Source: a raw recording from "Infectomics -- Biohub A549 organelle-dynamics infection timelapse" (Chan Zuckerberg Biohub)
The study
Live human lung adenocarcinoma cells (A549) carrying fluorescent reporters were imaged in 3D over time on Mantis, a combined label-free and light-sheet microscope. With this marker, 81 fields each were filmed of uninfected cells (well B2), Dengue virus at MOI 5 (well B3) and Zika virus at MOI 5 (well B4).

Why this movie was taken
It is one of the Dengue fields (well B3) of a systematic collection and was not chosen for what it shows. Left panel: fluorescence, green = CAAX-mScarlet (plasma membrane), magenta = H2B-IFP (nucleus). Right panel: label-free phase of the same field, a single plane. 0.260 µm per pixel; 11 frames, 120 min apart, from 5 h to 25 h after infection, taking the archive's 'hours post perturbation' as the first frame. Fluorescence is a projection that may not span the cells' whole depth, reduced in size and shown with gamma 0.7 and fixed contrast; the brightest parts can saturate. Bleaching, drift and focus are not corrected. No channel reports which cells are infected. Fields of one well can overlap, so they are not independent replicates.

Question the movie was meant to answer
How, if at all, do the shape, membrane, nuclei and number of cells in a Dengue-exposed well change between 5 h and 25 h?

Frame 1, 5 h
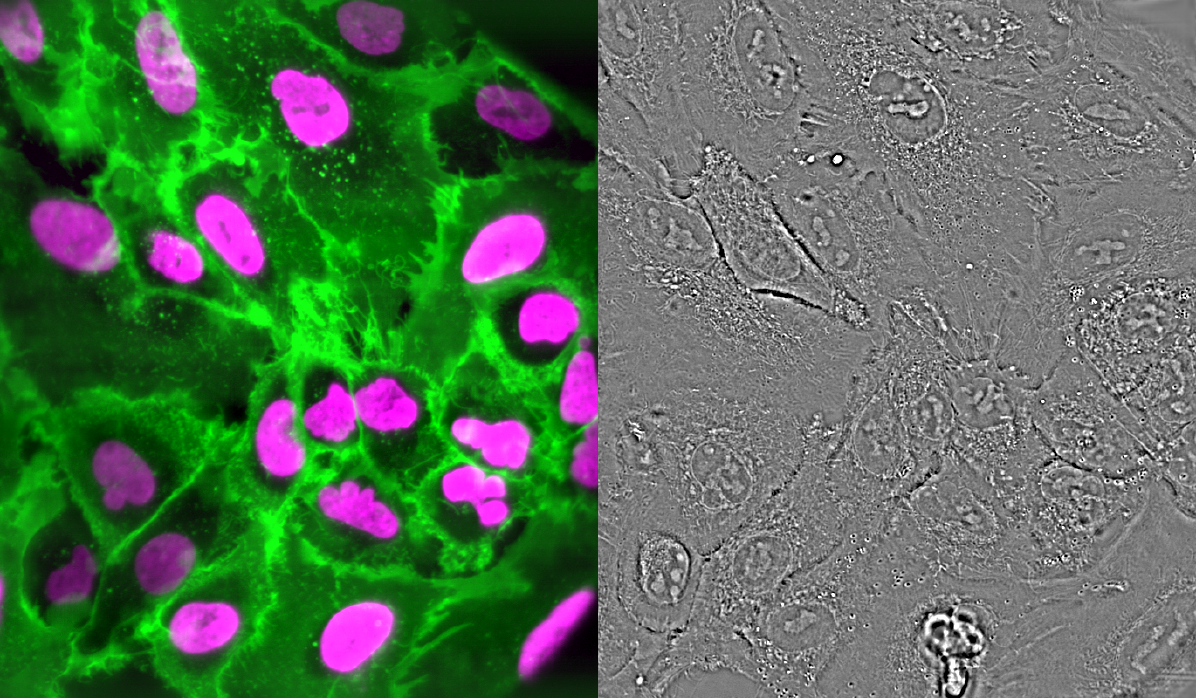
These A549 cells, a lung adenocarcinoma line, form a nearly continuous flat epithelial sheet. CAAX-mScarlet carries a lipid anchor that holds it on the inner face of the plasma membrane, so it outlines borders, ruffles and membrane taken into endosomes; H2B-IFP marks chromatin. Dengue is known to enter by endocytosis and copy its RNA in remodelled ER around the nucleus, with progeny usually released from roughly half a day onward. The experiment asks whether that burden alters cell shape, membrane, nuclei or survival; at MOI 5 most cells could be infected, but nothing here identifies which.

At 5 h the sheet looks largely intact. Most cells are broadly spread, with smooth oval nuclei, clear nucleoli and granular, organelle-rich cytoplasm around them; one cell near the right edge is markedly more granular than its neighbours, so such variety exists from the start. Fine membrane protrusions, filopodia or retraction fibres, concentrate where neighbours meet, and puncta beside one upper nucleus are probably endosomes. One compact, spindle-shaped cell lies among the spread ones.

A tighter cluster below the centre has lobed or indented nuclei, some paired across a shared border, perhaps sisters of recent divisions. A cancer line can show such nuclei without virus, so they are a baseline. No mitotic figure is evident. A refractile clump is probably dead-cell remains; it lies over a bright living nucleus, so any chromatin of its own would be hidden.

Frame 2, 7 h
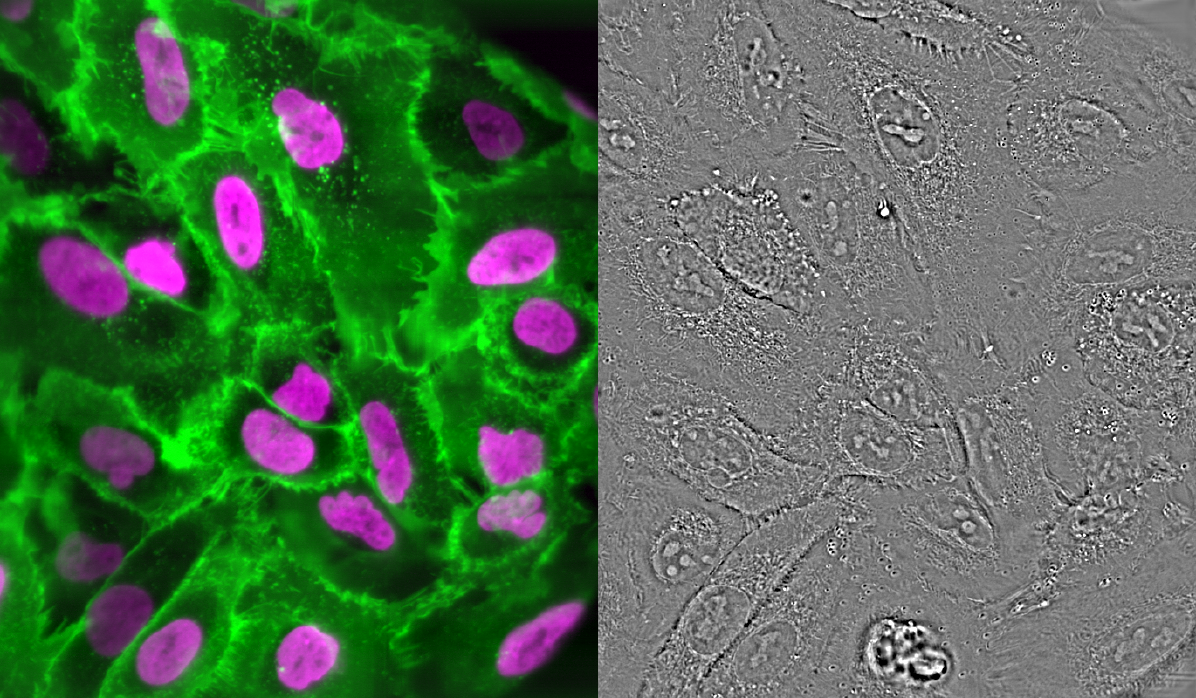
The crowded group below the centre rearranges while the sheet stays joined. If its nuclei are followed by nearest position, the indented left nucleus has become a smooth oval, its neighbour has settled above it across a taut, curved border, and the third has moved aside and elongated. The two lobed nuclei farther right also look less deeply divided, whereas the one below the group keeps its scalloped edge. Some nuclear folding is therefore reversible, probably reflecting crowding and cytoskeletal forces on a deformable envelope rather than breakup of a dying nucleus.

The CAAX-mScarlet-rich tangle of protrusions above the group has largely gone, consistent with contacts and edges turning over as cells shift. The compact spindle cell has drawn in its long tail and become broader and rougher.

No mitosis or new death is evident. H2B-IFP is dimmer in many nuclei, which may be bleaching or focus. Ordinary A549 motility could explain these changes; none points specifically to Dengue.

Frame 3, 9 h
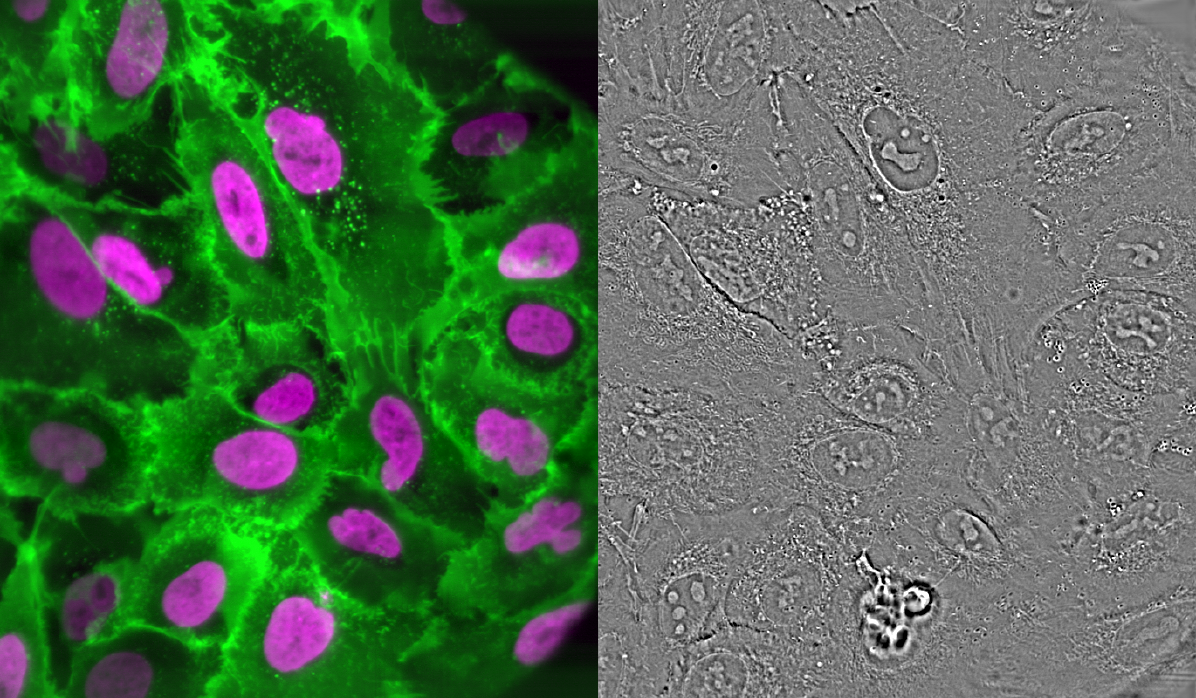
The cells keep remodelling while staying joined, and nuclear shape changes in both directions. In the crowded group the upper nucleus has lost its point and become a smooth oval, while the lower cell has spread outward with a ruffled margin and its nucleus has widened. The elongated nucleus beside them has instead pinched into a hooked end, and the lower of the two right-hand nuclei is again deeply lobed. This supports changing mechanical load on flexible nuclei over progressive damage.

The compact cell is probably flattening: its dense nucleus has lengthened and dimmed, though a small chromatin bud now projects from one end. Above the hooked nucleus, parallel CAAX-mScarlet-rich fingers suggest retraction fibres or interlocking protrusions at a moving edge.

The puncta around the upper nucleus persist at much the same size and contrast as at 5 h, as expected of a standing endosome population in which uptake and turnover roughly balance; they give no sign yet of altered traffic. No mitosis or new death is evident.

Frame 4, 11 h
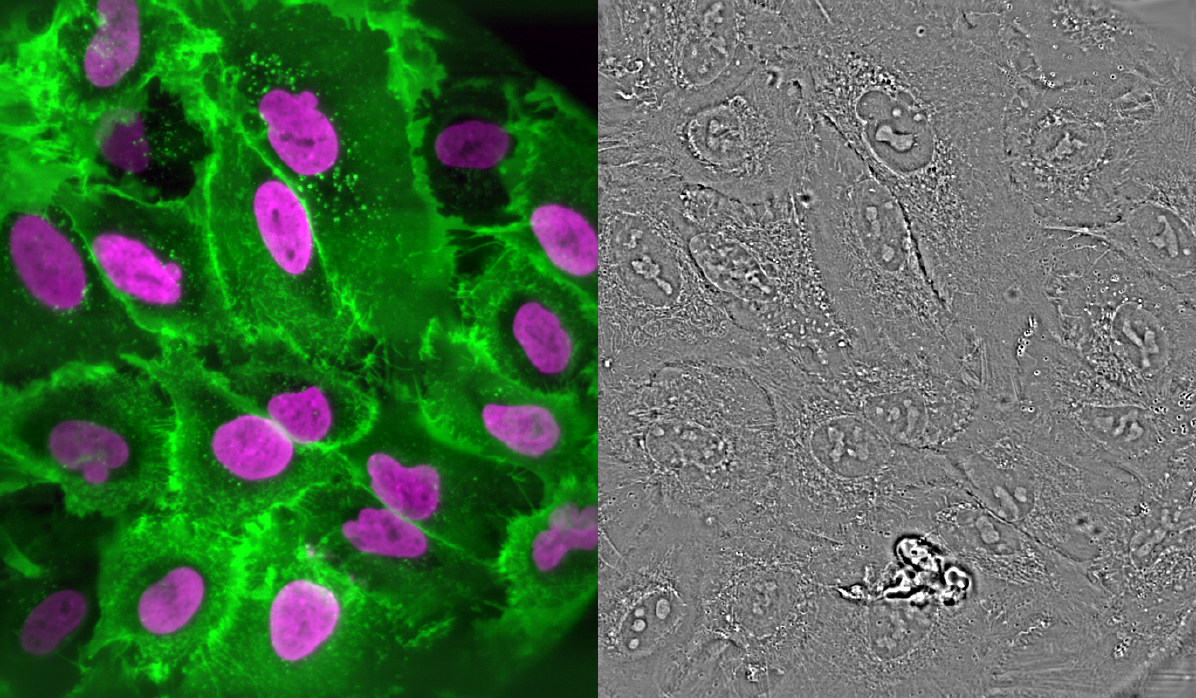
The once compact cell is now integrating into the sheet: its nucleus has broadened, its phase-dark edge has softened, and the chromatin bud persists as a small lobe beside the nucleus. This supports flattening over dying. Its neighbour with the long oval nucleus has slid against the upper cell, and a sharp phase edge marks their border, as expected of cells moving past one another.

In the crowded group, the upper nucleus has become notched and pressed against the one below. The hooked nucleus has uncurled and now faces another across a taut border, so such pairing can arise by migration and need not mean recent division. The upper cell's nucleus has deeper lobes, and the puncta that lie both above and below it now stand out more sharply. More membrane cargo in endosomes could do this, but so could a small change of focus.

The dark area around the faint upper-left nucleus is probably a weakly CAAX-mScarlet-expressing cell partly overlapped by a neighbour's lamella, since phase shows intact cytoplasm there. No mitosis, new death or Dengue-specific change is evident.

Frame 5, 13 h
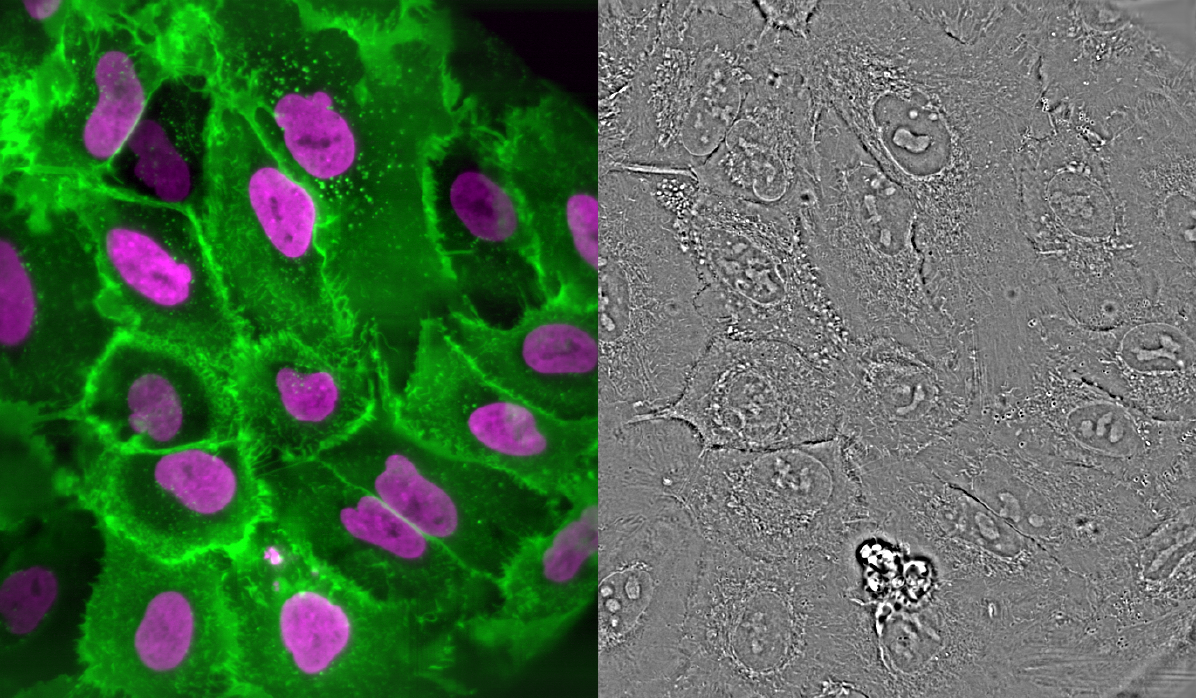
The crowded group has loosened by cells exchanging neighbours. If nuclear brightness and the small bud identify the cells, the lower cell has slid away from its notched neighbour, while the dimmer, budded cell to its left has moved in above it and turned its nucleus upright. A new taut border now joins these two, showing how quickly A549 contacts can be remade. The notched nucleus stays indented after its partner leaves, with CAAX-mScarlet puncta over the hollow, so an internal structure such as the Golgi-centrosome region may help shape it.

The uppermost left cell has moved down against the weakly labelled cell, whose nucleus is now notched and less covered, supporting the overlap explanation.

The refractile clump has moved clear of the nucleus beneath it, and small H2B-IFP-channel spots, faint there at 9 and 11 h, are now intense within it. They probably are chromatin from a cell already dead, although autofluorescence is possible. No nucleus is lost from the sheet to suggest a new death, no mitosis is evident, and these movements do not distinguish Dengue from ordinary motility.

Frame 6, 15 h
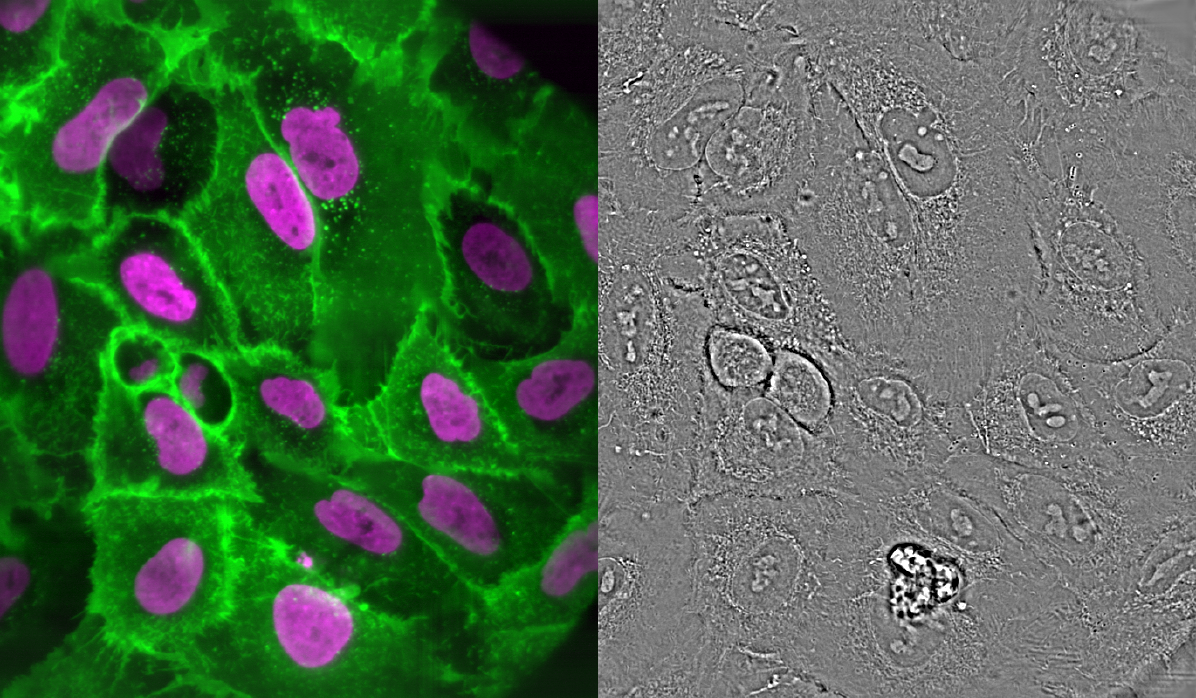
The dimmer, budded cell has probably divided, the first mitosis in this field. Where it lay spread at 13 h there are now two similar-sized rounded cells touching each other, each ringed by CAAX-mScarlet, with a sharp phase edge and a small, faint H2B-IFP mass. They inherit their parent's weak labelling and look like daughters just past cytokinesis, still rounded and re-forming nuclei. Rounding, chromosome separation and cleavage all fell between frames. Fragmentation of a dying cell is less likely, because neither body is shrivelled or blebbing, though the small, off-centre chromatin leaves some doubt. At least one cell in this Dengue-exposed well can therefore still complete division, but its infection status is unknown.

Neighbours pack around the pair, the lower cell moving up against them. The notched nucleus has smoothed to an oval, so its indentation was reversible. The paired lobed nuclei have separated, while the long oval nucleus now abuts the lobed upper one across a taut border: contacts keep being exchanged, with no clear new death.

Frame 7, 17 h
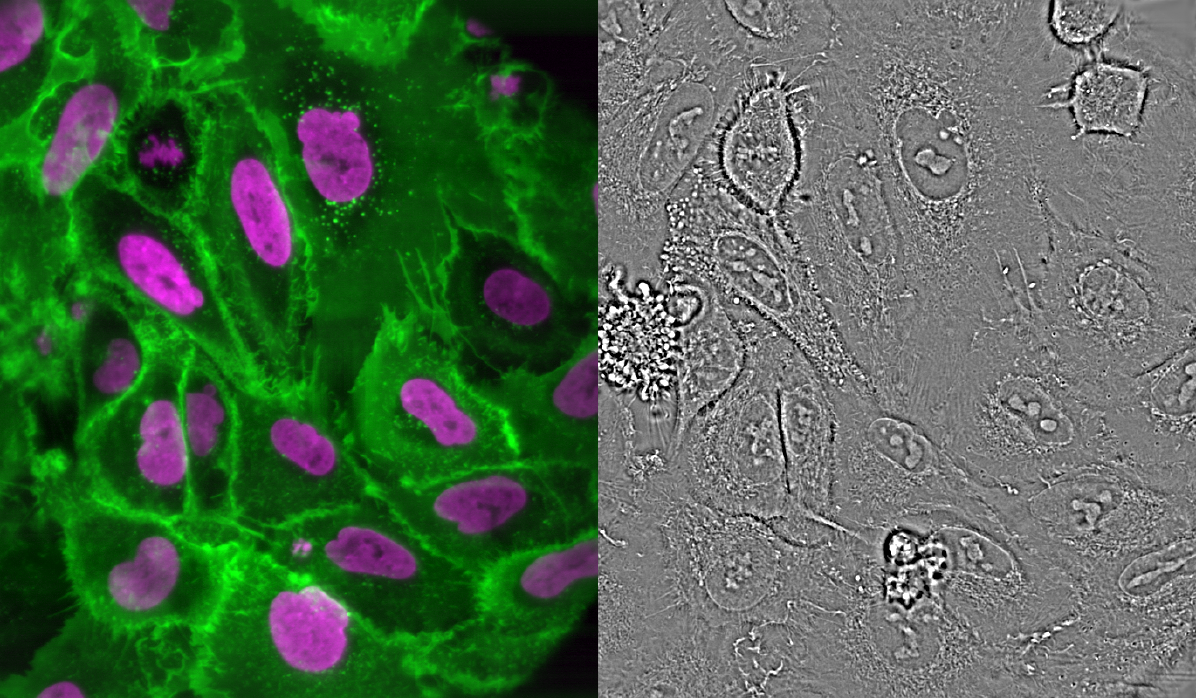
Division, and probably death, now occur side by side in this sheet. The 15 h pair were indeed daughters: both have flattened and rebuilt dim nuclei, one with a small bud like its parent's, and the lower cell now sits between them. Above, the weakly labelled cell has entered mitosis: its envelope-bounded nucleus has become a ragged bar of condensed chromosomes, probably at or near metaphase, while its drawn-in body stays tethered by retraction fibres. At the upper right, a spread cell has apparently given two compact bodies joined by a narrow bridge, each with a small H2B-IFP mass, consistent with late division.

At the left edge, the spread cell with a smooth oval nucleus has probably died. A single, heavily blebbed mass with two small H2B-IFP fragments lies in its place, suggesting apoptosis, and a gap has opened beside it. A violently blebbing division is a weaker alternative: in an uninfected field of this experiment a milder blebbed body with small H2B-IFP masses is followed two hours later by two nuclei. Dengue can kill cells, but one probable death of unknown infection status, amid continuing division, cannot be attributed to it.

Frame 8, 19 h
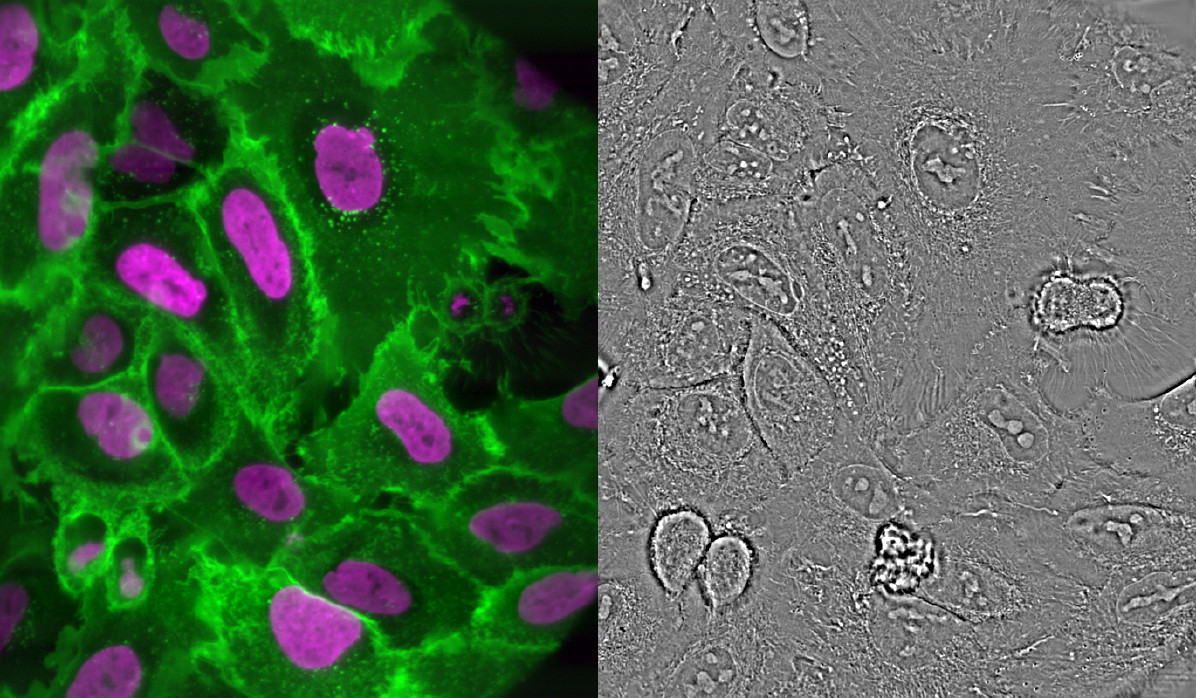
Division has become the main activity in this sheet. The weakly labelled cell that was at metaphase has split its chromosomes and body: two dim, similar-sized interphase nuclei now face each other across a thin new CAAX-mScarlet border, all within two hours. The upper-right pair also looks like completed division, since a spread cell with a rebuilt nucleus and nucleoli now lies there.

Two more cells have probably divided. The right-hand cell with the oval nucleus has rounded up into a furrowed, two-lobed body with condensed chromatin in each half, probably in cytokinesis, anchored by retraction fibres. At lower left, the cell with the curved nucleus has given two rounded, touching daughters with small chromatin masses.

The blebbed body is almost gone from the left edge. It may have detached or been carried out of view, because neighbouring cells have shifted the same way and cover the gap, so its end was not seen. Puncta below the upper lobed nucleus remain close to its rim, typically about 4 µm away as they have been since 13 h, against 6-10 µm before, consistent with endosomes held near the cell centre. Proliferation continues, with no clear new death, though infection status remains unknown.

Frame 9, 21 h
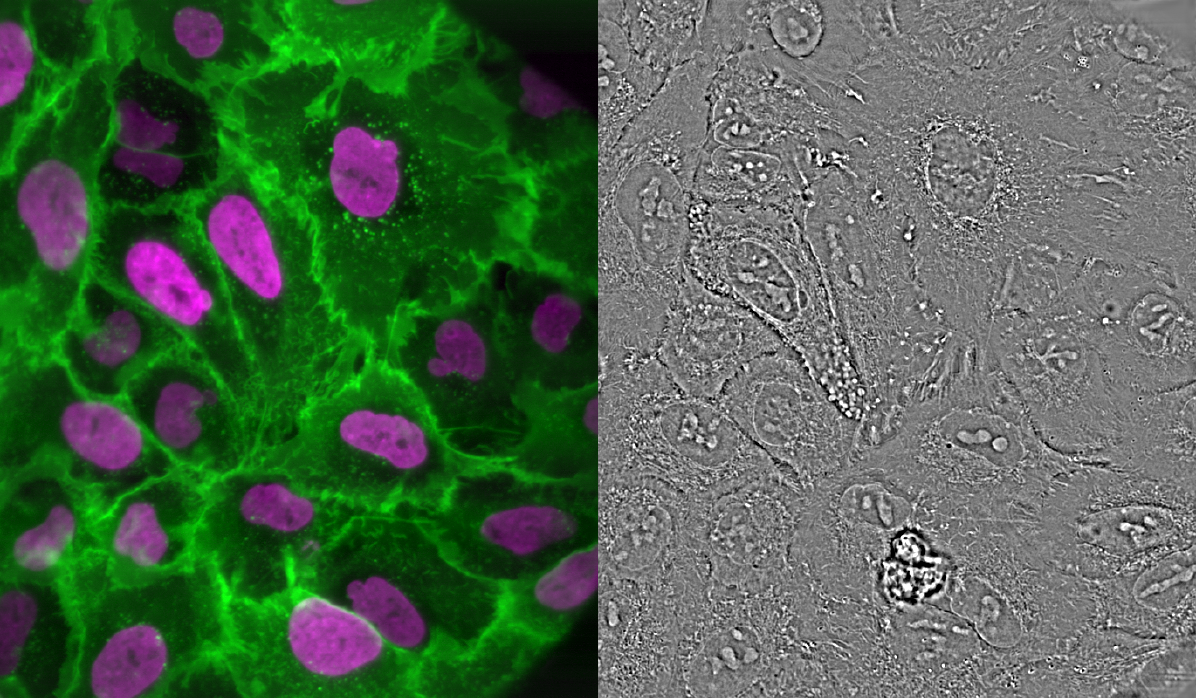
Both divisions under way at 19 h have succeeded. The furrowed right-hand cell has become two spread daughters with separate nuclei and clear nucleoli, filling the space its rounding had opened. The lower-left pair has flattened too, rebuilding larger, irregular nuclei, so at least these cells finish cytokinesis and respread within about two hours.

The cell with the brightest H2B-IFP nucleus is doing something different, continuing a change already under way. It was tapering at 17 h and had granules in its tail at 19 h; now it is a narrow wedge with a sharp phase edge, and larger phase-bright granules crowd the tail tip. Their brightness, like that of nucleoli, suggests dense contents such as lipid droplets or lysosomes, concentrated as the cell narrows; its intact nucleus and nucleoli argue against late death. Early virus-induced stress, migration or approaching mitosis all remain possible.

Beside it, a daughter of the 15 h division now has a crescent nucleus with CAAX-mScarlet in the hollow and a small bud. The ring-like membrane feature seen over the lower neighbour's nucleus at 19 h has vanished, so it was transient. No clear new death is evident.

